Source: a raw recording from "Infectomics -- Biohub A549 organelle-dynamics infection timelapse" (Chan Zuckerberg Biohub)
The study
A collection of live A549 human lung adenocarcinoma cells carrying fluorescent reporters, filmed with or without virus to follow organelles during infection. With this marker there are 16 Zika fields (well B2) and 4 uninfected fields (well A2). Fields of one well may overlap and are not independent replicates.

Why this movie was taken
It is one of the Zika fields (MOI 5), not chosen for what it shows. Left: light-sheet fluorescence, green = SEC61B (endoplasmic reticulum), magenta = pAL17 (viral infection reporter). The archive labels the well G3BP1; SEC61B is inferred from the plate name and signal pattern. From general knowledge, not the record, such sensors are anchored in the endoplasmic reticulum and relocate to the nucleus when cut by the viral protease. Right: label-free phase, one plane, same field. 67 frames, 30 min apart, 3 to 36 h after infection (the start time relies on the archive's 'hours post perturbation'); 0.227 µm per pixel. Fluorescence is a projection that may not span the full cell depth, with gamma 0.7 and fixed contrast; bright parts can saturate. Bleaching, drift and focus are uncorrected.

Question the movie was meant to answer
Do the reporter's location, the endoplasmic reticulum signal and cell shape change over time after Zika virus is added, and in which cells?

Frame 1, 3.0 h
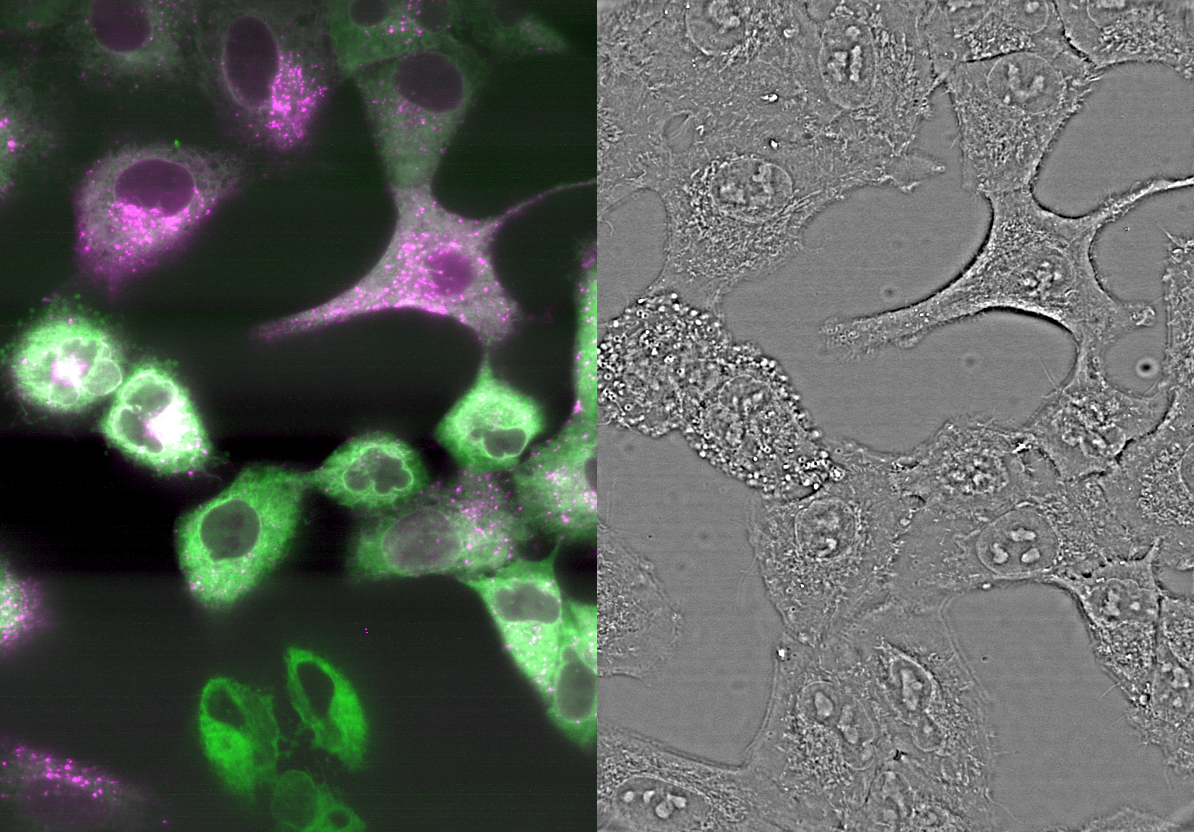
These A549 lung carcinoma cells carry two reporters tied to the endoplasmic reticulum (ER), the membrane system Zika virus takes over. SEC61B, a subunit of the ER translocon, marks the sheets, tubules and nuclear envelope where membrane and secretory proteins are made. Zika RNA is translated into a polyprotein at the ER, cut partly by the viral NS2B-3 protease, and replicated in pockets of ER membrane. If pAL17 works like a related ER-anchored sensor that Zika protease can cut [PMC9640912], cleavage should free it to enter the nucleus, so its location would report viral protein activity cell by cell.

At 3 h most cells look like they are before that switch: SEC61B fills the cytoplasm and outlines nuclei, while pAL17 is cytoplasmic, often in puncta beside nuclei that stay darker. The puncta may be reporter in lysosomes or aggregates. One central cell and the spindly cell above it have some nuclear-area signal, but uninfected cells of the same line show a similar faint nuclear signal at this time, so it is a baseline and not a sign of infection. Reporter levels vary widely, and the lowest cells show SEC61B with almost no pAL17, so they may be unable to report infection. Several nuclei are deeply lobed, as some are in uninfected fields, and two adjoining cells are already compact and densely granular. Zika damage usually comes later, so these are probably pre-existing differences or stress, and form each cell's own baseline.

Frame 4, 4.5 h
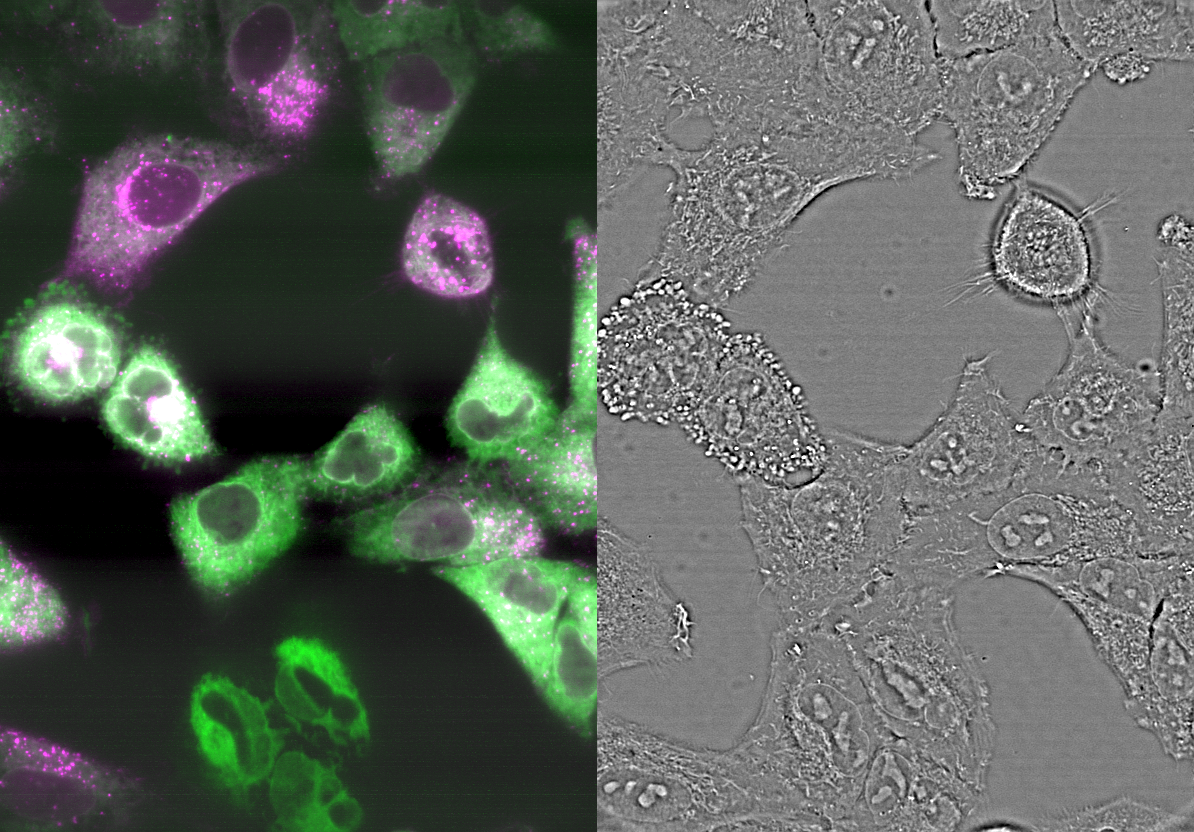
The spindly, pAL17-rich cell has rounded up, probably to enter mitosis. It narrows and pulls in its long processes through 4.0 h, then within the next half hour becomes a compact, refractile ball held by thin retraction fibres. pAL17 now surrounds an irregular dark centre, as expected if condensed chromosomes exclude ER membrane after nuclear envelope breakdown, though the chromosomes are unlabelled. Stress or early death could also round a cell; separation into daughters would settle it. Its earlier nuclear-area signal is not evidence of viral cleavage, because uninfected cells carry a similar faint signal.

No other cell shows a clear new shift of reporter into the nucleus. In the upper-left cell, pAL17 redistributes from a patch beside the nucleus to its rim, consistent with ER or vesicle rearrangement. Two SEC61B-bright cells reshape their lobed nuclei within single 30 min steps, so lobing here is flexible, probably mechanical, and a poor infection marker. The granular pair has gathered its bright bodies at the margins, where small SEC61B-positive protrusions suggest blebbing.

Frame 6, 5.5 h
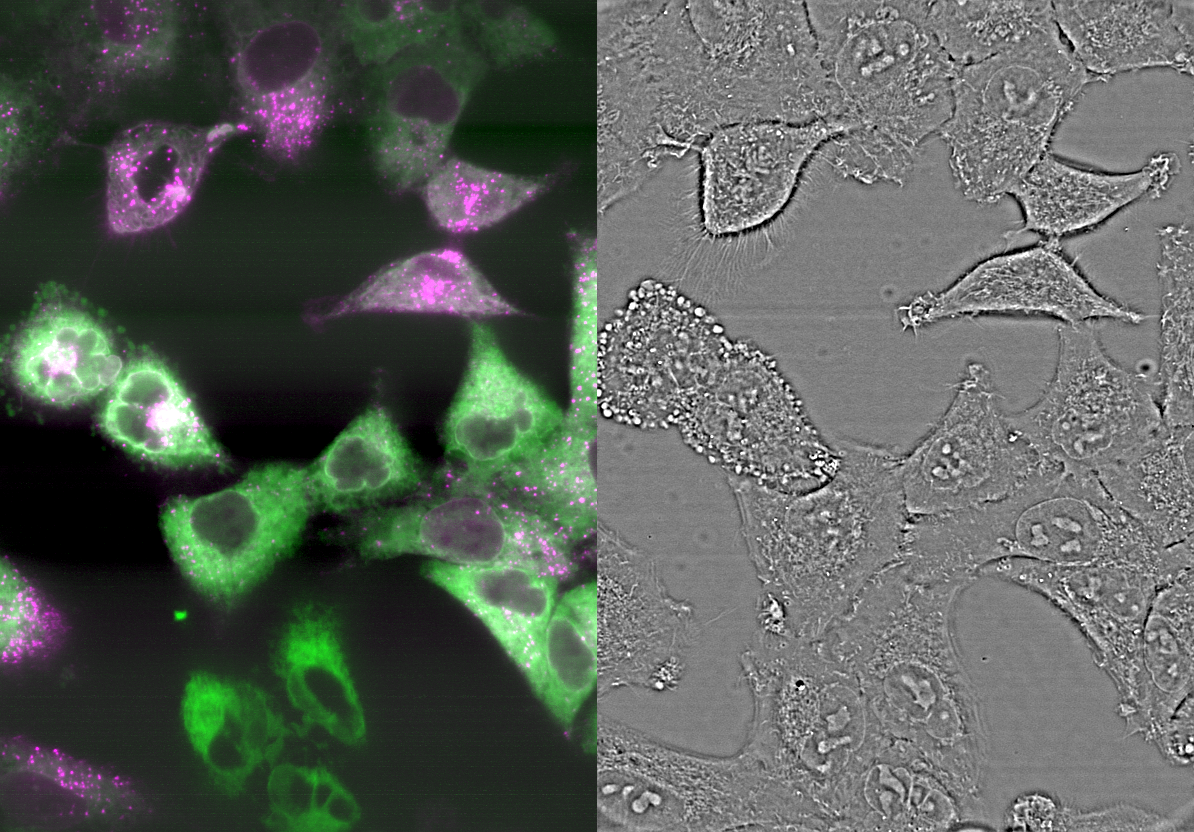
The rounded cell was in mitosis: by 5.0 h it has cleaved into two blebbing daughters joined by a narrow neck, and by 5.5 h both have respread into tapered cells still touching at a pAL17-rich point, probably the midbody. Each daughter inherits puncta, which regather into a cluster, as vesicles do when microtubules refocus at the centrosome. Neither daughter shows clear nuclear pAL17 accumulation.

The upper-left cell now follows. At 5.0 h pAL17 streaks cut into its nucleus from a juxtanuclear patch, probably envelope folds pulled in by centrosomal microtubules; by 5.5 h the cell has contracted onto retraction fibres around a sharply dark, probably chromosomal centre. Its earlier rim redistribution, which I read as general ER rearrangement, was probably prophase.

Early exposure to virus has therefore not blocked division here, though neither cell is shown to be infected. The central cell keeps its nuclear-area signal without a clear rise, and the granular pair persists.

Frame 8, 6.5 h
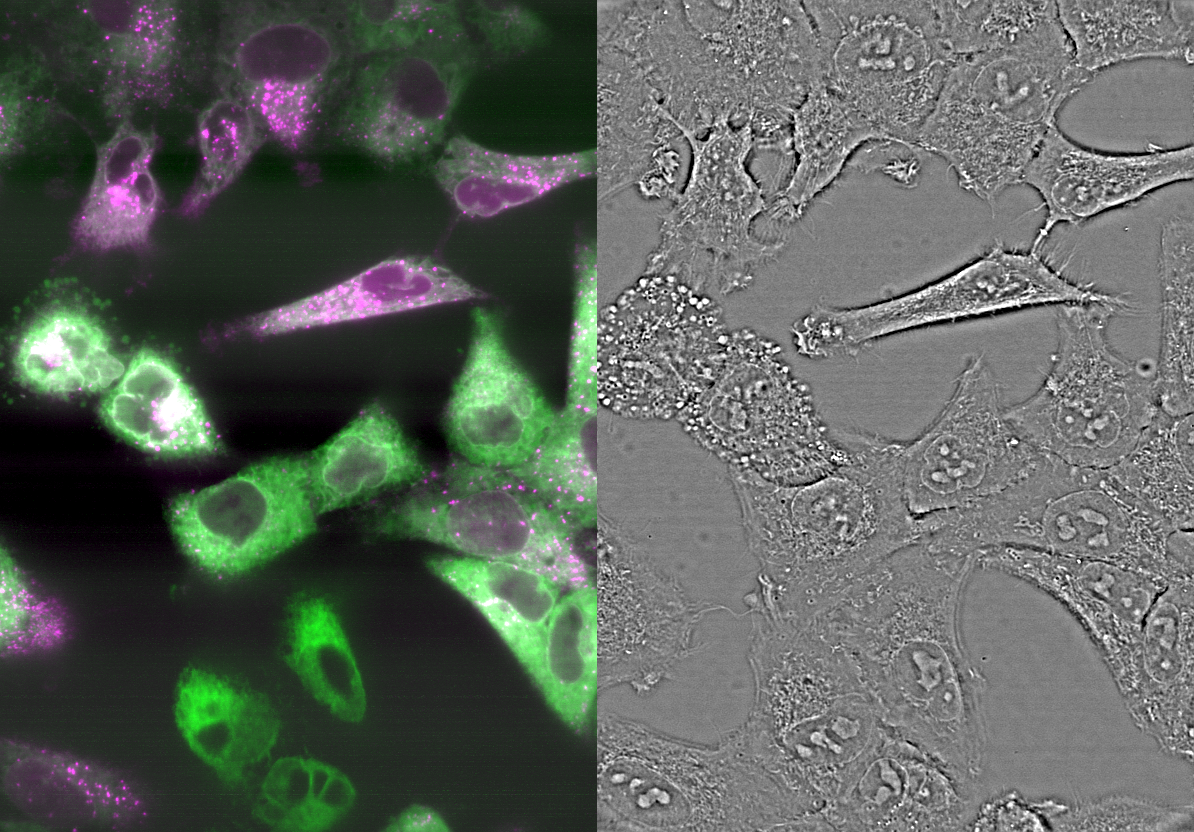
The upper-left cell completes division, confirming that its contraction was mitotic. By 6.0 h it is an elongated, blebbing body, consistent with late anaphase or cytokinesis, when the contracting cortex drives blebs. By 6.5 h two daughters are respreading on either side of a gap, and one has pAL17 puncta clustered against a deeply indented nucleus, as expected around a centrosome.

The first daughter pair moves apart while still linked by a thin pAL17-containing strand, so final abscission probably lags behind respreading. Their nuclei have re-formed, one folded into a crescent, and carry smooth pAL17 signal with little SEC61B. ER lying over the nucleus should carry both, so some reporter is probably nuclear. It need not mean protease cleavage: the daughters' nuclei are about as bright as their parent's nucleus was before division, and in an uninfected field a dividing cell's nuclei carry the same faint signal before and after mitosis. A little free or trimmed reporter that enters nuclei without virus would explain this, scaled to how strongly each cell expresses it.

The central cell shows no clear rise, and the granular pair remains attached.

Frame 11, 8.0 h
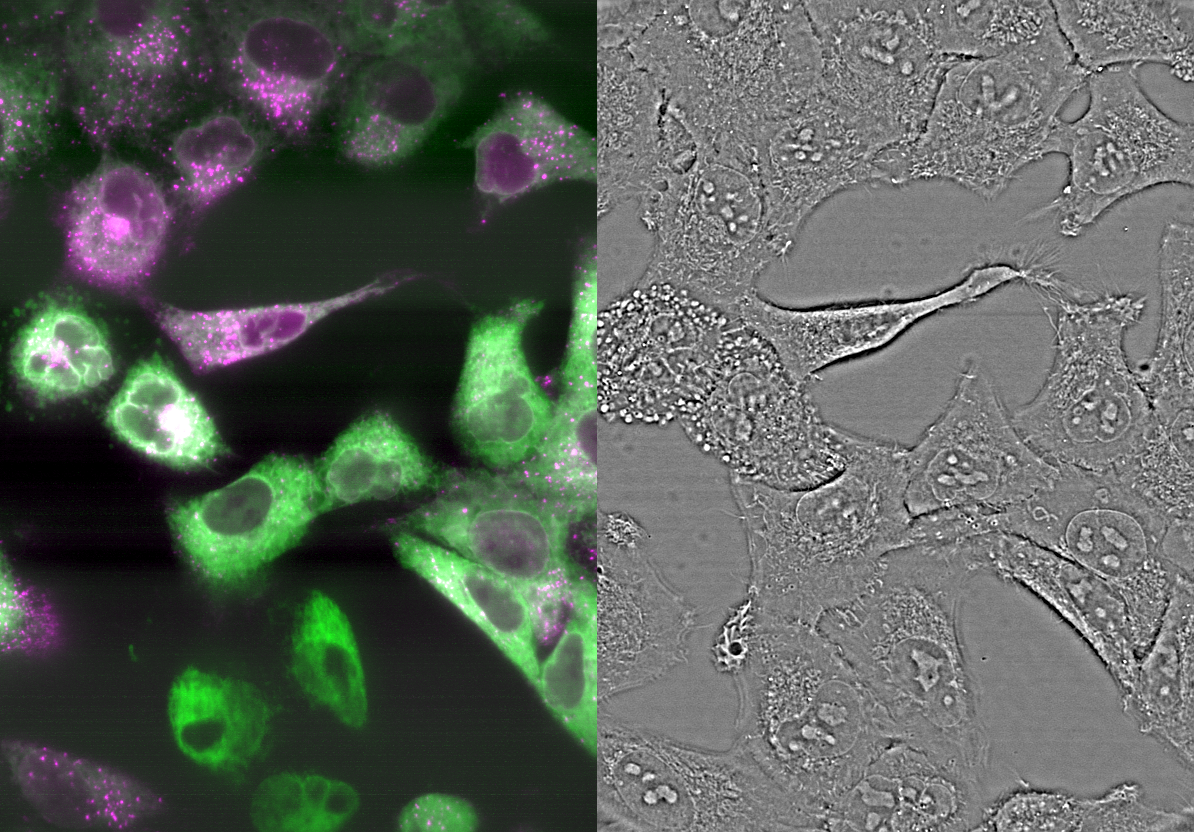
The four daughter cells are returning to interphase, and the first pair finally separates. The strand still joins those sisters at 7.0 h but is not visible from 7.5 h, so abscission was probably completed about two hours after cleavage. One sister retracts and spreads out; the other reverses its shape, broadening toward the granular pair while its former front thins into a tail, as expected when a migrating cell repolarises.

The upper-left daughters flatten, their nuclei expand, and several nucleoli become distinct, suggesting that ribosomal RNA synthesis has resumed. One keeps a compact pAL17 cluster in its nuclear indentation.

In the first sisters, smooth nuclear pAL17 persists as the nuclei round or refold, so it is not just a passing effect of envelope closure. The second pair is fainter, as its parent's nucleus was before dividing, so each pair seems to inherit its own reporter level. With similar faint signal in uninfected nuclei, there is still no sign of viral cleavage. The central undivided cell shows no clear rise, and neither granular cell detaches.

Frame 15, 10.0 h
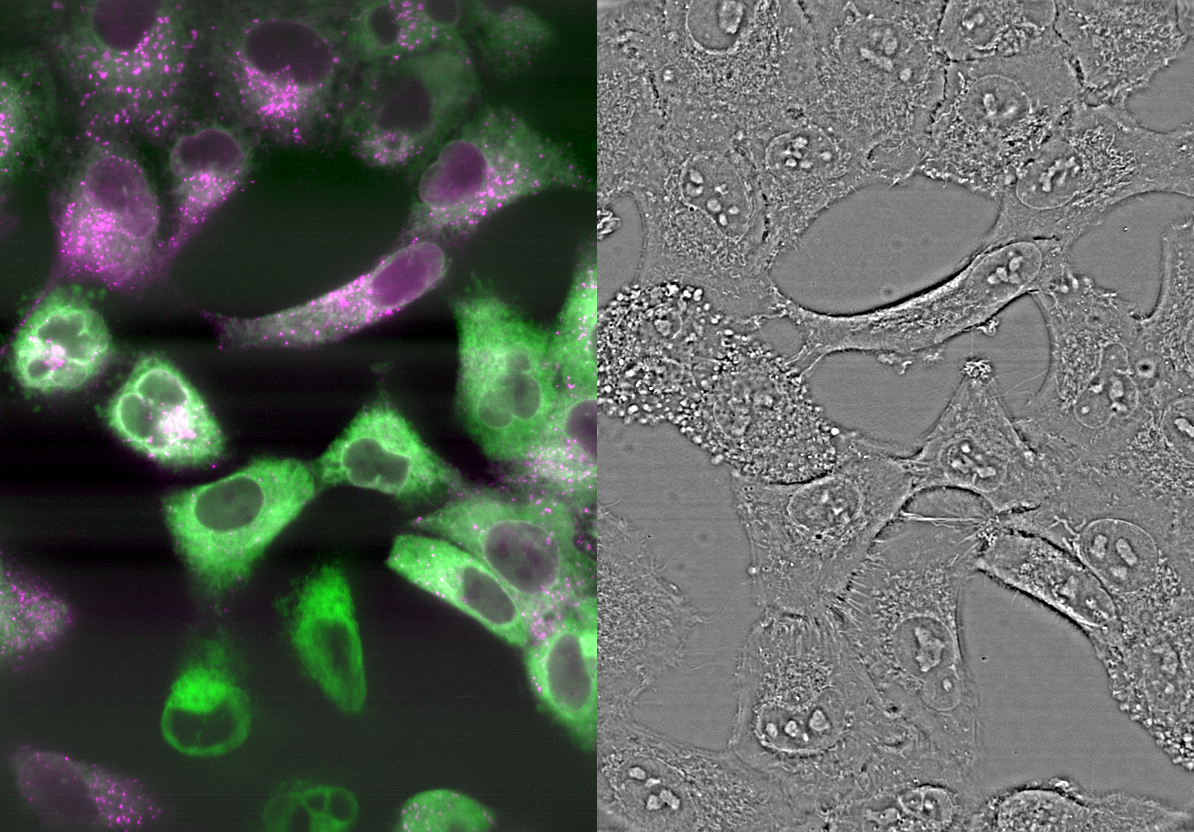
The divided cells keep remodelling without a new infection switch. The spindly first sister reverses direction: its nucleus unfolds by 8.5 h and then moves into the end facing its sister, which becomes the blunt leading end while the opposite side narrows to a tail. Its turn toward the granular pair was therefore brief. Smooth nuclear pAL17 persists in both sisters through this reshaping at a nearly constant level, so folded envelope cannot explain it. A flat level is what a baseline nuclear pool predicts; protease building up in the cell should make it climb.

In the upper-left daughter, the compact pAL17 cluster loosens by 9.0 h into puncta beside a smoother nucleus, as expected if centrosome-focused vesicles redisperse in interphase.

Lower down, one pAL17-poor cell shifts SEC61B-rich ER to one side of its nucleus. Polarisation could do this; so could viral ER reorganisation, but its reporter is too weak to test that. The neighbouring bilobed nucleus refolds around an ER-filled cleft, while the granular pair stays attached.

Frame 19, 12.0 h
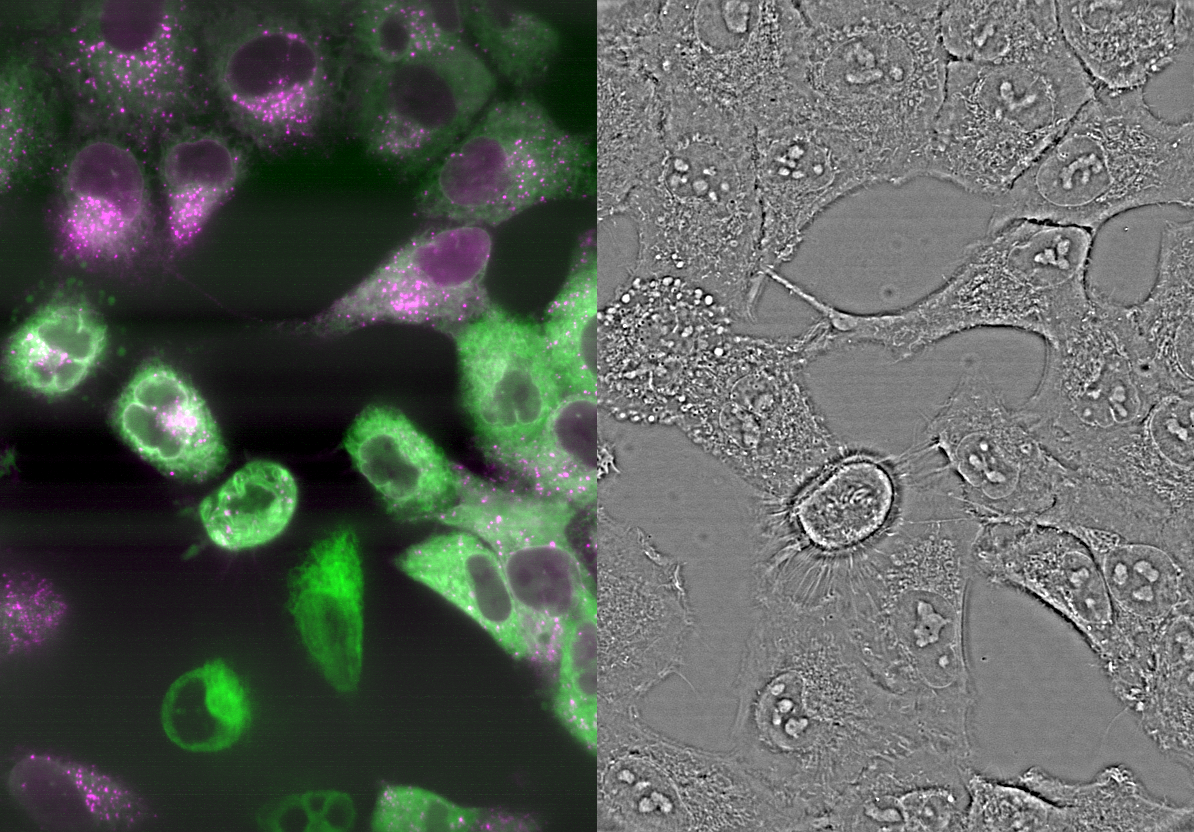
Another cell is entering mitosis about half a day after virus addition. The SEC61B-rich neighbour below the granular pair stays spread with a smooth nucleus through 11.5 h, then by 12.0 h rounds onto retraction fibres. Its ER condenses into thick, curved sheets around an irregular dark centre, probably chromosomes after envelope breakdown. Rounding also breaks its broad contact with the bilobed cell, which becomes more compact. Stress remains possible until daughters appear.

The spindly first sister draws in its rear to a thin tail and broadens against its neighbours, probably because adhesion there slows migration. Its nuclear pAL17 persists without a convincing rise.

The upper-left daughters regather pAL17 puncta beside their nuclei, so the earlier dispersal was reversible vesicle traffic. In the lower pAL17-poor cell, the ER cap swings around the nucleus as the cell reshapes, favouring polarity over a fixed viral ER compartment. The lower granular cell loses refractile bodies at its margin but stays attached.

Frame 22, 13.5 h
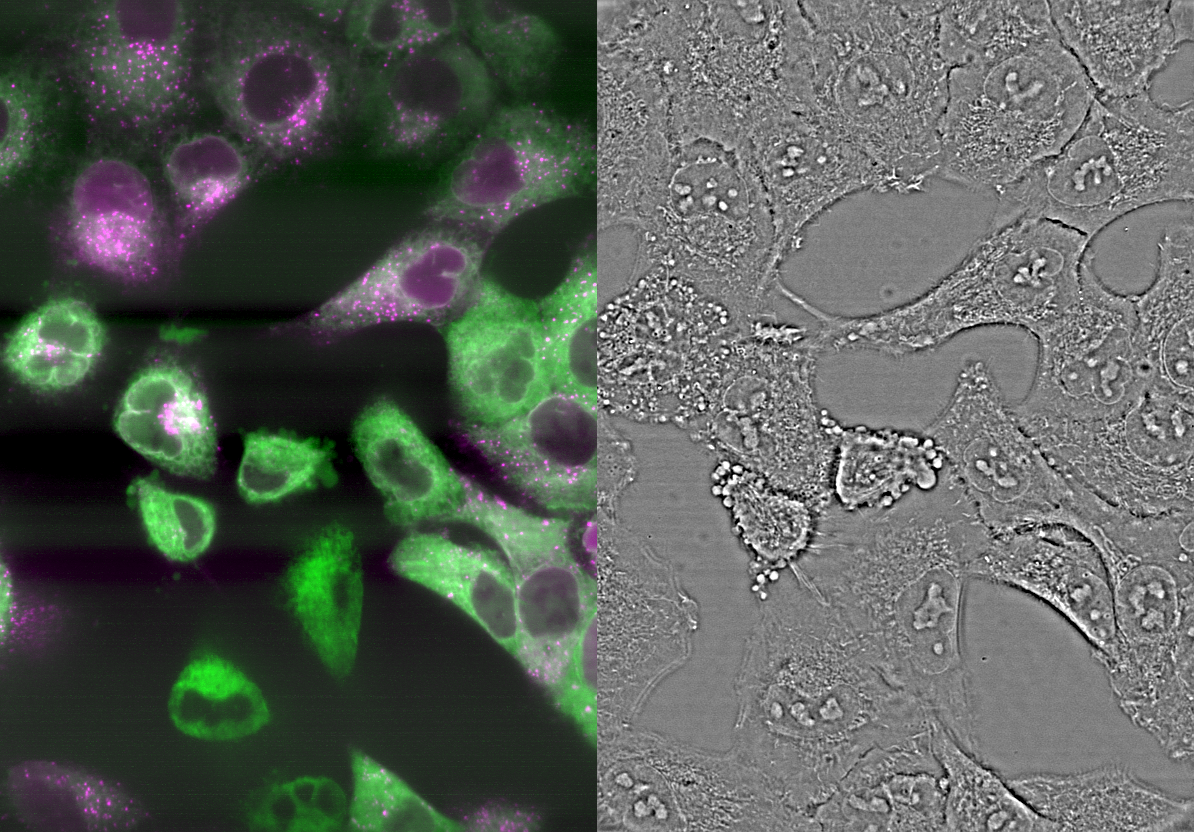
The SEC61B-rich cell completes division, confirming that its rounding was mitotic. Through 12.5 h it stays round with ER packed around a dark centre; by 13.0 h it has split into two blebbing daughters, and by 13.5 h each has a clear nucleus rimmed by SEC61B, consistent with ER membranes rebuilding the envelope. The daughters remain compact and blebbed half an hour after cleavage was first seen, whereas the first sisters had largely respread by then. Slower re-adhesion or crowding could explain this; viral injury is only a guess.

Their new nuclei show no obvious pAL17 enrichment, as expected because the parent carried little reporter; such cells can say little about infection.

The spindly first sister's nucleus becomes notched by 13.0 h while keeping its pAL17, again showing that its shape and reporter content are separable. One upper-left daughter has slightly clearer nuclear pAL17, too small a change to call cleavage. In the lower pAL17-poor cell, the ER cap swings back around the nucleus, further favouring changing polarity.

